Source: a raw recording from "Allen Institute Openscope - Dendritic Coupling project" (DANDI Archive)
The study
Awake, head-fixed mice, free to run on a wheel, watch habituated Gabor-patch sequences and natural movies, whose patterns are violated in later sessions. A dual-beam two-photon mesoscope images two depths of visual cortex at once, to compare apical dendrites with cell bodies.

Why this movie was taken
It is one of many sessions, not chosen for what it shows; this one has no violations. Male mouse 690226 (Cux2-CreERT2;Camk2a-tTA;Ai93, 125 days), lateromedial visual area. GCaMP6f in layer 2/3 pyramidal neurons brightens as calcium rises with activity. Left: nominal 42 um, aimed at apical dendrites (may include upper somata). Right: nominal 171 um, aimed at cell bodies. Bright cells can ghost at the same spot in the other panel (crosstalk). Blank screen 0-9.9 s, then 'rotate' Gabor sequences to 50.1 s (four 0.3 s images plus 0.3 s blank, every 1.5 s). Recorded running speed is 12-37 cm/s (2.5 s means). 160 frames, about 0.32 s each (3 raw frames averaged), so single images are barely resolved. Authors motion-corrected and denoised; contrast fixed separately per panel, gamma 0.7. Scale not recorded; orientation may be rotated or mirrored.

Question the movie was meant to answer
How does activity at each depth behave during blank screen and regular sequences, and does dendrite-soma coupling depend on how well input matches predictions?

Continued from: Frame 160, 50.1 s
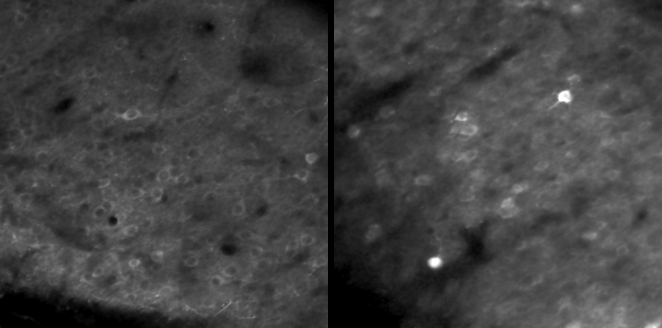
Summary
Layer 2/3 pyramidal neurons turn synaptic input into spikes and dendritic events, both of which GCaMP6f reports as calcium. During the blank screen (0-9.9 s), the running mouse's neurons already fired sparse, staggered bursts, probably sustained by recurrent and state-related drive. Gabor sequences brought no obvious surge: small groups of cells kept replacing one another across cycles. Some bursts were abrupt (deep cell, 17.0-17.6 s), some built over a second or more (deep cell, 13.9-15.4 s) and some came in two bouts (deep cells, 32.1-34.0 and 48.2-50.1 s). At 19.5-20.5 s diffuse neuropil brightened by up to about 8% across nearly the whole field at both depths, with widespread shallow dendrites. The broadest deep co-activation followed (20.8-22.1 s, more than ten cells, with changing members), though its peak barely exceeded what shuffled timing gives. Shallow dendrites flashed briefly, sometimes at several sites together (15.4, 19.2-19.9, 35.0-35.3 s). Where a soma and an attached process lit up together (25.5, 26.2, 36.6, 40.7-41.0, 49.5 s), the process usually dimmed first, probably because thin dendrites clear calcium faster.

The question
The movie answers this partly. Activity was sparse and asynchronous at both depths: active sites averaged about 7 deep and 6 shallow in the blank, and 8 and 5 during sequences, with the deep excess mainly at 20-30 s. No site was convincingly locked to the 1.5 s cycle; a weak or selective response, especially in the deep plane, could be missed. Coupling is visible only within a plane, as in the shallow neuron beside the small vessel profile (26.2, 36.6, 41.0 s), the ring soma beside the very bright cell (49.5 s) and deep cells with proximal processes (27.1, 34.0, 50.1 s). Candidate links across depths stayed unproven or weakened (19.9, 31.8, 35.0-35.6, 39.7 s), and the shallow plane contains somata. Whether coupling depends on prediction is not answered, because no violations were shown.

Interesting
1. The neuron beside the small vessel profile lit its long branch in each of its strong bursts, whereas the very bright margin cell saturated at 45.1-46.0 s with short processes and almost no long one. In layer 5 cells, about 40% of somatic events weaken on the way to the tuft (PMC6974354), so backpropagation may depend on cell or burst pattern. Repeated filling: fairly sure; mechanism: unsure, since branches may lie out of plane. Test with fast volumetric imaging plus patch recording.

2. The field-wide neuropil rise near 20 s came just before the deep co-activation, as mean running speed fell from 21 to 12 cm/s. Shared feedback or arousal input could do this. Moderate confidence that it is neural: it is too large for crosstalk and too slow to resemble the brief interictal-like events seen in one of seven mice of this genotype (PMC5604087), but brain movement in depth remains possible, and a similar rise occurs in a recording from a still mouse. Distant dendrites are a weaker case: of ten pairs of sites tested, only the tissue edge and one lateral margin clearly covaried beyond shifted data. Test with pupil, depth tracking and silencing of feedback axons.

3. Two filled-looking cells were not static. The very bright shallow cell sank to about a fifth of its starting signal by 27.1 s, then saturated again at 33.4 and 45.1 s without measurable image drift; the round deep cell dimmed by 35.0 s, then brightened with its process. Filled nuclei need not mean unhealthy cells. Fairly sure; overexpression could still contribute. Test with a calcium-independent structural marker and repeat imaging across days.

